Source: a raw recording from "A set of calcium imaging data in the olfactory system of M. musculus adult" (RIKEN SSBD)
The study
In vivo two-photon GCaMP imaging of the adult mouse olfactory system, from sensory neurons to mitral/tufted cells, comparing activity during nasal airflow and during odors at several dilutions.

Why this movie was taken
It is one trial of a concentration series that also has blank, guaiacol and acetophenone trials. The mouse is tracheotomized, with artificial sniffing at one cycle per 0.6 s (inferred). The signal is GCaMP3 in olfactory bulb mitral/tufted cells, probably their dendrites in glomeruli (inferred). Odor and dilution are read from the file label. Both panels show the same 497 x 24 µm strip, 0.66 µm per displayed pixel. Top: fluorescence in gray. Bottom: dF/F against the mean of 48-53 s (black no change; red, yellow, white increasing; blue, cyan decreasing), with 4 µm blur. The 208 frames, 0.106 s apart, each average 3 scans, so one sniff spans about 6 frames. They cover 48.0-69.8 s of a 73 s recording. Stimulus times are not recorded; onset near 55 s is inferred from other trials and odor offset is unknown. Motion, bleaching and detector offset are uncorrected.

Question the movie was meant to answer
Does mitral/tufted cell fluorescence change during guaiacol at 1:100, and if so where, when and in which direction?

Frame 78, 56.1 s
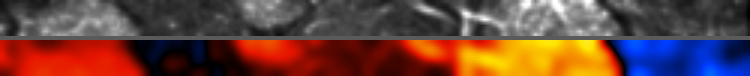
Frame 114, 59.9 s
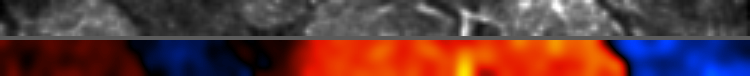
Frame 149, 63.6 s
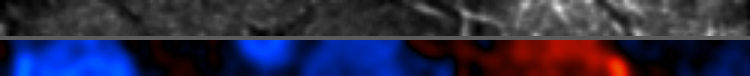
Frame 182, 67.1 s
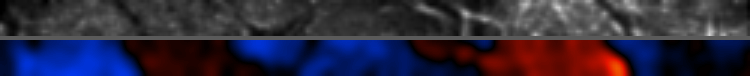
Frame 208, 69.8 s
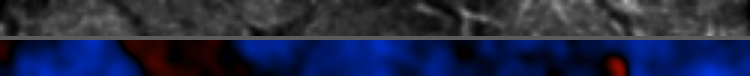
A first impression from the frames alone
Odor offset uncovers a hidden deficit in patches that had seemed fully adapted. The patches' mitral/tufted dendrites are only slightly below baseline at 61.1 s. By 61.7 s, about one sniff later, they lie 25-30% below it, and they stay there for seconds. If adaptation had simply ended their odor response, offset should have changed little. Near-baseline calcium during late odor was therefore probably a balance: continuing guaiacol drive on top of a collapsed resting or airflow drive. My notes say the blank moves the patches down during the valve period and back up at its end, so valve closure should raise them here. An active inhibitory off-response is the main rival. The fall is seen; the balance is inference.

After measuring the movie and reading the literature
Excited smell patches lose airflow rhythm after odor
When a strong odor stopped, two smell-processing patches that looked almost back to rest sank well below it and nearly stopped following the breathing rhythm for a few seconds, which suggests that the odor had still been driving them.

What decides the cause could not be run: no sensory-terminal imaging, inhibition block or variable odor duration is available. Stimulus times are inferred and each condition is one trial in one mouse.

The fall is real. Guaiacol 1:100 first raises the left and middle patches, then their signal fades to slightly below rest. Near 61.4 s (inferred odor end) it falls again: on the colour scale from about -0.10 to -0.27 on the left and -0.09 to -0.20 in the middle. It stays low for seconds and recovers only partly in the excerpt. The break from the earlier fade is clear on the left; in the middle a straight line nearly reaches it. In-plane motion, clipping and repeated frames do not explain it, nor do frame averaging or the choice of zero, which could change its size only.

Rhythm is more telling. Before odor, both patches follow each 0.6 s sniff. Late in the odor the left patch still oscillates (0.148 against 0.155) but at 92 degrees of the sniff instead of 170. After offset the oscillation nearly vanishes (0.016) and then regrows at 170 degrees. This suggests that the odor was still driving a patch that looked idle. A caution: the oscillation was already shrinking over the last sniffs. This masked state was seen in two patches in one of five movies.

The after-effect itself is broader. Across four odor movies, 12 of 14 excited region-trials lie below baseline after odor, and 10 of 14 keep half or less of their rhythm; 0 of 6 suppressed region-trials lose that much. The swap between odors is the best control: acetophenone suppresses the two patches, which recover at offset, while the neighbouring region it excites shows the deficit. Blank also releases the two patches upward at the end of its valve period.

Against a simple rule: the rightmost region stays above baseline just after guaiacol 1:100 and 1:300, possibly because odor lingers there; excitation does not predict the deficit across tiles in guaiacol 1:100 or 1:300; and the order with concentration fades within seconds and is confounded with file order.

I favour weakened airflow drive after excitation, possibly in the sensory neurons, at about 58%. Inhibition or hyperpolarization caused by the patch's own activity remains a serious rival. The nearest paper opened, PMC8059884, already ties sub-baseline M/T calcium to reduced input, and PMC4585128 describes peripheral habituation. What may be new is the loss of airflow rhythm; the likely source, Iwata et al. 2017, was not readable.

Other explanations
1. Active inhibition at offset, or local inhibition / afterhyperpolarization recruited by the patch's own excitation, about 28%. For: fast fall, lost rhythm, region-specific. Against, weakly: suppression by acetophenone ends at offset, but that may be a different inhibition or reduced input. Needed test (block, terminals) cannot be run here.
2. The fade simply continuing, about 6%. For: M colour level close to a straight line; shrinking rhythm before offset. Against: L break, flat level afterward, repeats in 1:300 and 1:900 where responses were still +0.2 to +0.3 at 61.1 s.
3. Valve or airflow change, about 3%. Against: blank moves L and M upward; the far-right region's amplitude rises 0.032 to 0.094 at the same moment.
4. Image artefact, about 2%. Depth shift cannot be excluded, but would not give odor-specific region swaps.
5. Blood-volume darkening as main cause, about 3%; may add to the slow part. Not measured.

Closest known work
Nearest opened: PMC8059884 (passages). M/T calcium suppression usually accompanies below-baseline glutamate input, with OSN adaptation one proposed cause. Same: lost input as a cause of sub-baseline M/T calcium. Differs: suppression scored from odor onset to 0.5 s after offset; passages show no post-excitation loss of airflow rhythm.
PMC4585128 (passages): M/T GCaMP2 glomeruli habituate for minutes after 30 s odor, attributed to peripheral adaptation. Same: after-effect of odor in glomeruli. Differs: tests odor responses, not airflow rhythm.
PMC5719977 (passages): mitral GCaMP3 responses fall to about half in 15 s. Differs: no offset level in passages read.
PMC6397952 (passages): spikes of some M/T cells signal concentration decrements. Differs: contrast within a sniff.
PMC3578271 (passages): 3% OFF juxtaglomerular cells, 2% OFF glomerular regions; possible inhibitory source.
PMC4219419 (passages): mitral cells occasionally, tufted cells never, showed off-responses.
PMC13116878 (passages): resting glomerular activity depends partly on airflow.
PMC8474650, PMC8127944: nothing on a post-odor deficit in passages read; PMC11908152: no keyword match.
Lecoq 2009 not available.
Left as new, if not in the unread source: the airflow rhythm itself drops out after odor excitation, with a phase-shifted rhythm just before offset.

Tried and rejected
- 'More excitation, deeper deficit' across 30-px tiles: failed in gua 1:100 (rho 0.26, p 0.22) and 1:300 (0.14, p 0.51), weak in 1:900 (-0.37, p 0.07), held in acetophenone (-0.68). Blank also gave -0.58, so this correlation is not specific to odor excitation. Against amplitude ratio: 0.16, 0.19, -0.49, -0.90, blank 0.00. Tiles are not independent.
- 'The right region is a clean exception that keeps its airflow rhythm': narrowed; in 1:100 its post-odor rhythm is at the late-odor phase, and in 1:300 it sinks to -0.08 then -0.14 with amplitude 0.100 then 0.075.
- The far-right region is not perfectly restored: -0.12 in 1:100 and -0.10 in acetophenone at 62-64.5 s, amplitude ratio 0.78-1.03.
- Comparing raw brightness between movies: dropped; scaling may differ.
- M's level step alone as decisive: dropped.
- Spill-over from the right region into L: rejected; the gap (x 150-225) shows amplitude 0.010 then.
- Processing: the panel is 3-scan averages, smoothed, with 48-53 s as zero and detector offset kept. These change percentages and could hide events under 0.1 s, but cannot create opposite offset changes in L/M between guaiacol and acetophenone. The excerpt ends at 69.8 s, so full recovery is unseen. Depth motion and raw 28 Hz data were not checked.

